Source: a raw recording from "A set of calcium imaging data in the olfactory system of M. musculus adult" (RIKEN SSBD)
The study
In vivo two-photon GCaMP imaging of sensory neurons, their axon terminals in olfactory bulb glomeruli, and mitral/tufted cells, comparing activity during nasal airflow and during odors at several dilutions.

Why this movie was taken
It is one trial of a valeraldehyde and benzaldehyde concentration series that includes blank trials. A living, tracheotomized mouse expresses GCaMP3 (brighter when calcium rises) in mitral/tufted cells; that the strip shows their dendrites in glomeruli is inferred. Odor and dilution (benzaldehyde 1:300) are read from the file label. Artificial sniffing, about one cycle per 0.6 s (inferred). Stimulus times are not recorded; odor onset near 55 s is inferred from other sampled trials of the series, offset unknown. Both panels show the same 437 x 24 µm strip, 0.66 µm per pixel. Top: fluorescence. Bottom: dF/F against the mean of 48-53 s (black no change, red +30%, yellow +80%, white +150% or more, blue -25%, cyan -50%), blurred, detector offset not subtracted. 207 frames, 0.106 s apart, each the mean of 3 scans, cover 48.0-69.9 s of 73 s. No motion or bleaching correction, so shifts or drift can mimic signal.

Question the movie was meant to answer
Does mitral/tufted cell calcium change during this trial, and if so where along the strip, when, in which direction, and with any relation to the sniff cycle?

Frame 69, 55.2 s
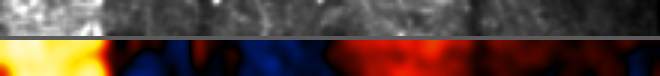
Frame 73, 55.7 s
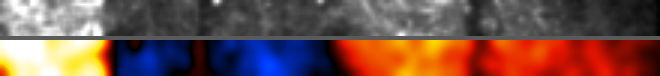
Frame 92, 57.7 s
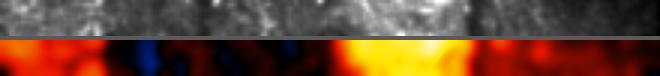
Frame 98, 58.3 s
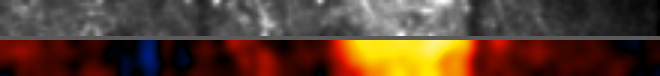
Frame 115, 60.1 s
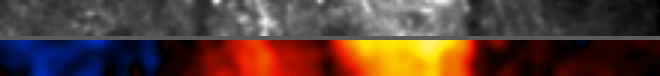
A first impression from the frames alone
Odor-period suppression largely skips the nearest neighbour, and its timing matches the outermost tuft. Seen: while the outermost tuft is at its plateau, the streak patch falls to about -13%. The burst patch, which directly borders the active tuft, is on average only a few percent low. The streak patch recovers from about 57.1 s and turns positive from 58.3 s as the outermost tuft fades, although its own adjacent neighbour near the second gap is still pulsing at +80-87%. Inference: if this is lateral inhibition, the source follows the outermost tuft, one glomerulus away, and not the strongest current neighbour, so the inhibition would be selective and not graded with distance. Established: periglomerular and short-axon-type interneurons can link glomeruli unevenly. Alternatives are inhibition from glomeruli outside the strip, adaptation of that inhibition, odor antagonism or reduced airflow drive in the streak patch's own receptor neurons, and slow excitation overtaking inhibition.

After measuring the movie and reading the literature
Dimming patch does not follow the outer patch
During benzaldehyde one patch of mouse olfactory-bulb output dendrites dims and recovers as a patch two places away flares and fades, but in both valeraldehyde trials opened it dims at least as much without that flare, so the timing match is not good evidence for a selective inhibitory link.

Nothing here can test the cause directly: no trial isolates the outer glomerulus, no sensory terminals were imaged, inhibition was not blocked, and every condition is one trial in one animal. What can be asked is whether the timing match singles out the outer patch.

The match itself is real. During benzaldehyde 1:300 the streak patch, presumably dendrites of one glomerulus, dims by 18% while the outermost patch brightens by 175%, and recovers as that patch fades. It holds in 2 of 2 benzaldehyde trials, with both events about a second later at the weaker dose.

It does not generalise. In 2 of 2 valeraldehyde trials the outer patch is not excited, yet the streak patch dims by about 26% and stays low until near odor offset. A model fitted to the main trial predicts the wrong sign there. In the one blank trial the outer patch rises 16-24% without sustained streak suppression, though that rise may be below threshold. The first reader's refuting condition is met, with the caveat that the odor differs.

Nor is it specific. In benzaldehyde the streak patch climbs almost linearly: elapsed time alone correlates at 1.00 and 0.97. The climb passes baseline, to +35-44% before offset and +74% after, which suggests late excitation of this glomerulus rather than release from inhibition only. Against my reading, at the weaker dose outer patch and time fit equally, and the outer model carries over between the two benzaldehyde trials less badly than a ramp. Recovery also tracks fading of the tuft near the second gap in 3 of 4 odor trials, so that tuft may contribute.

The neighbour's sparing is seen in the main movie: 23% of burst-patch columns fall below -10%, against 84% of streak columns. But it is clear in only 1 of 4 odor trials; in valeraldehyde both patches fall throughout, and in the blank only the burst patch falls. Even in the main movie its bright dendrite falls about 20%, and brightening of the adjacent gap suggests stray light masking part of the drop.

So, in these trials, odor suppresses the streak patch by a route that does not need the outer patch in valeraldehyde; that the same holds in benzaldehyde is inference. Reduced sensory drive and GABA inhibition remain open. Published glutamate imaging favours reduced drive, while optogenetic mapping already reports sparse, unorganised lateral inhibition. Sources outside this narrow strip cannot be seen, and the source paper was not found. I score the finding low.

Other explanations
1. Outer tuft inhibits the streak patch in benzaldehyde, another source acts in valeraldehyde. For: 2 of 2 benzaldehyde trials, including the shared delay and better cross-trial transfer. Against: not needed in 2 of 2 valeraldehyde trials; time alone fits as well or better within each trial. About 12%.
2. Inhibition from the tuft near the second gap. For: it is excited in 4 of 4 odor trials and in none of the early blank windows, and streak recovery is anticorrelated with it in 3 of 4 (56-61 s: -0.89, -0.82, -0.60). Against: in Bz300 it stays near +110% while the streak recovers, and in Val2700 it shrinks to about +5% while the streak stays at -19%. As sole source about 8%; as a contributor it cannot be excluded.
3. Artefact. Motion, bleaching and clipping do not produce the streak dip. Stray light probably accounts for part, not all, of the burst patch's sparing in Bz300. As full explanation of the dip, below 5%.
Mechanism within the best explanation, untested: (a) reduced or antagonised receptor drive then late drive, favoured by PMC8059884; (b) broad or selective GABA inhibition from unseen glomeruli. Burst and streak patches fall together in valeraldehyde but only burst falls in the blank, so one uniform source is doubtful. I cannot separate (a) from (b).

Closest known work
Nearest, PMC6367436 (passages read): optogenetic mapping in mouse; strong lateral inhibition of mitral/tufted cells comes from a few unorganised glomeruli (about 5%), with inhibitory-spot rate roughly constant to 1 mm. Same: selective inhibition not graded with distance. Differs: it drove sources directly. Left as new here: only an untested candidate pair in one animal.
PMC4801895 (passages read): inhomogeneous but distance-dependent inhibitory fields; describes Fantana 2008 (not opened) as finding sparse, distance-independent inhibition.
PMC11908152 (passages read): two-photon mitral/tufted glomerular imaging, benzaldehyde included; excited, suppressed and sign-changing glomeruli. Same: heterogeneous suppression. Differs: sign changes with concentration, not a source-target timing match.
PMC8059884 (passages read): suppressed mitral/tufted calcium nearly always accompanied by suppressed glutamate, little evidence for lateral inhibition.
PMC6597857, PMC4219419: search hits, not opened.

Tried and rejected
Burst-patch sparing as mere averaging: rejected, since 23% against 84% of columns differ in Bz300. Motion and clipping as cause. One outer-tuft model for all trials: wrong sign in valeraldehyde. Adding the tuft near the second gap: better in Bz300 (R2 0.94) but worse prediction elsewhere. Lag as test of direction: uninformative, correlation -0.94 to -0.98 for lags 0-1.3 s in Bz300. Onset order: unusable, sniff-cycle swings of 8-15% hide the first frames. Subtracting the full gap signal: early burst -32%, streak -43%, so magnitude depends strongly on background. Positive control: same traces find the outer tuft at +175% and both valeraldehyde dips.
Excerpting: files cover 48-69.9 s of 73 s, averaged over 3 scans, in one 24 um strip; sources outside the strip are invisible, and the baseline includes spontaneous bursts.

